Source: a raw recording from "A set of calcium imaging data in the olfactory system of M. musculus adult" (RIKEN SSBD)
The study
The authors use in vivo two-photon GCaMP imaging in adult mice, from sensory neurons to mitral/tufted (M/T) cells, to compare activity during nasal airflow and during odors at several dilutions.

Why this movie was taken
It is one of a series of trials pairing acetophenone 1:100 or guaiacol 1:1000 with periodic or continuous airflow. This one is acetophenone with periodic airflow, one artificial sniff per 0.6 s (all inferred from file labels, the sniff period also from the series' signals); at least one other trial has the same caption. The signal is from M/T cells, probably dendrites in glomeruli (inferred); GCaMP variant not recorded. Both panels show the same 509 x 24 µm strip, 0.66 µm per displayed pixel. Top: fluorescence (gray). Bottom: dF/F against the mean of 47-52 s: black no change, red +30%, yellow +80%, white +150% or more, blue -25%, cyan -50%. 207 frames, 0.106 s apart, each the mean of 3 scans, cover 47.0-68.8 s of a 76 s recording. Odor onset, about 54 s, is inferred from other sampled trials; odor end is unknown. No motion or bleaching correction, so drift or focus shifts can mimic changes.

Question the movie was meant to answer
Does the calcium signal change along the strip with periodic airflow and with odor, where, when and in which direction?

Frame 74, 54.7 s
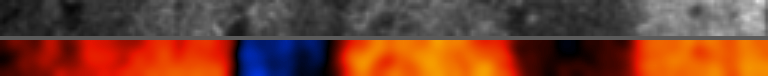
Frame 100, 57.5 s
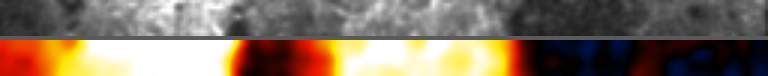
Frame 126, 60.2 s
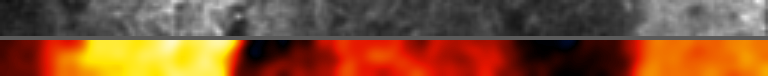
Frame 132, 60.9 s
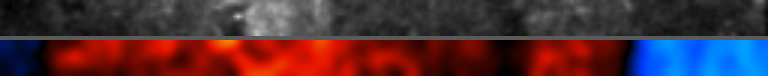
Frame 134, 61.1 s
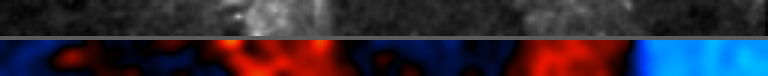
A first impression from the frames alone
The two odor responders appear to swap firing order during the odor, and the middle unit's late after-bursts may continue the same delay. Seen: at odor arrival (54.7 s) the middle unit is ahead, about 50-60% against 15-35% in the far-end unit. In the last odor cycle (60.2 s) the far-end unit is already near 85% while the middle unit is still in a trough near 30%, and it peaks about 0.1 s earlier. After odor, the middle unit's small bursts (61.3-63.6 s) come about 0.25 s later in the cycle than its odor bursts. Known: M/T spike phase within a sniff can carry odor information and can change with drive strength. Inference: adaptation or growing inhibition delays the middle unit sniff by sniff, so order within the sniff changes at constant odor. The after-bursts would then be the end of that shift and not a separate rebound. The notes treat weakening and late bursts separately and do not report the reversal.

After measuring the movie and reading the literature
One smell unit slips later with each sniff
In both pulsed-airflow trials of one smell, one of two responding units in a mouse olfactory bulb slipped about a hundredth of a second later with each sniff, while in both continuous-airflow trials, recorded earlier by file number, the two stayed together.

Two limits come first. Airflow mode is confounded with file order: both continuous trials (129, 130) precede both periodic ones (131, 132). And no airflow or odor trace exists, so the cause cannot be tested. Everything below concerns one pair of units in one field, probably one animal.

During acetophenone, two units respond strongly once per artificial sniff. The first reader saw the middle unit start slightly ahead of the far-left unit and finish behind it. The pixels bear this out. The initial lead is small, 7-15 ms, and the middle unit tended to lead before odor too. It then slips: -7, 8, 19, 34, 48, 55, 75, 81, 84, 84 ms over ten sniffs in the main movie, flattening at the end. Rise, peak and fall all move. Measured against a third, airflow-locked unit, the middle unit slips by 13 ms per sniff and the left one by 2.

The drift occurs in 2 of 2 periodic trials (8.8±0.8 and 11.5±0.7 ms per sniff) and in 0 of 2 continuous trials (0.5±0.5 and 0.1±0.3), where the units still pulse at 0.6 s. Indicator decay, sampling beat, pixel saturation and display gamma do not produce it. The delay fills the middle unit and stops at its edges.

The middle unit weakens as it slips. In continuous flow it also weakens, to about 0.70, without slipping; at a similar loss in the periodic trials the lag is 48 and 20 ms. Weakening alone is therefore not enough. Airflow pattern, the odor waveform it creates, or trial order must matter; I cannot separate them.

The second half of the idea is not supported. After odor, the middle unit's bursts step about 200-240 ms later relative to the airflow-locked unit in both trials. The first gap is 0.81-0.83 s, then about 0.6 s. The reader named such a jump as refuting the link, although a sudden extra delay from falling residual odor is not excluded. The bursts sit half a cycle from the unit's own pre-odor airflow response, as if inverted (inference).

My explanation, inferred at about 50%, is channel-specific adaptation expressed as delay. Its site, receptor or bulb, is untested. The nearest paper I opened, PMC4672005, already reports that adaptation delays mouse M/T spikes, typically by 4-24 ms by the seventh sniff. What is left as new is the change of order within a pair, its size, and its absence in the continuous-airflow trials. The likely source paper could not be read and may show it.

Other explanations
1. Trial order or slow change of state, not airflow: about 25%. The order is fully confounded; for it, 132 drifts more than 131; against it, the change is a step between 130 and 131 with none between 129 and 130.
2. Different odor waveform at the epithelium in the two airflow modes: about 35%; overlaps with adaptation, not separable without flow or odor traces.
3. Indicator decay or a higher trough: less than 5%. Decay correction leaves the slope; rise, peak and fall all move.
4. Sampling beat: less than 3%. Null slope SD 0.4 ms/sniff; simulated fixed lags give slopes of -2 to 0.
5. Saturation or display gamma: less than 3%. Never-bright pixels, bright pixels and linear gray all give 11.5-11.6 (main) and 8.4-8.9 (131) ms/sniff.
6. Motion, focus or pump timing: less than 5%. L holds to R2; the delay fills M and stops at its edges.
7. Linear mixing of an L-phase burst with a growing after-burst: less than 5%. It would need to be about 4-15 times its observed size in most late sniffs.
8. Lateral inhibition from R2 alone: about 10%. R2 responds more in continuous trials, without drift.
9. After-bursts as an inverted airflow response: about 45%. They sit 280-285 ms, about half a cycle, after M's own pre-odor airflow phase in 2 of 2 trials. Residual odor is the alternative; neither was tested.

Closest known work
PMC4672005 (opened), nearest: awake-mouse M/T spikes. From sniff 1 to sniff 7 of a constant odor, adaptation lowers amplitude and delays excitatory responses (median 4.1 ms; sharp responses 15-24 ms). Same: delay with repeated sampling. Left as new: a change of order within one imaged pair, a delay of about 60-90 ms by sniff 10, and its absence in the continuous-airflow trials.
PMC8059884 (opened): glutamate input to M/T cells; adapting or facilitating transients over inhalations, but latency differences between glomeruli described as consistent across repeated inhalations. Differs: this pair is not consistent.
PMC3610170 (opened): M/T imaging, anesthetized vs awake; the passage returned did not address this.
PMC3027679 (not opened, abstract only): nasal flow rate reshapes bulbar odor response in rat.
PMC5179112 (not opened, abstract only): respiration gates M/T responses.

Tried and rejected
Rejected: decay, sampling beat, saturation and gamma, onset erosion alone (all edges move), edge or motion cause, mixing with the after-burst, amplitude loss alone.

Measurements against my reading: slopes also rise with file number, 0.5, 0.1, 8.8, 11.5. The drift flattens after sniff 7-8. The initial lead is only 7-15 ms, and M already led before odor, so the order change may partly be a switch from airflow phase to odor phase. L itself is 17-30 ms early on sniff 2. M's after-burst phase relative to R2 moves earlier only slightly in main (about 420 to 397 ms) and not consistently in 131, so I withdraw the stronger 'drifts back' argument. The sniff-10 fit window touches odor offset and is biased low (null with 100 ms lag returns 82-85). Trough finding failed on some sniffs in 129 and 130. Guaiacol, unit R1: periodic 305, 339, 349, 361, 355 ms for five cycles, continuous 469, 468, 466, 469, 472; but amplitude collapses in the periodic trial (1.3 to 0.11), there is one trial per mode, and the order is again continuous first.

Could the raw-data handling have made it? Averaging 3 scans, strip excerpting, 8-bit gray, gamma, smoothing and offset clipping apply equally to all four trials and the tests above fail to produce it. The single plane and unaveraged scans could not be checked.

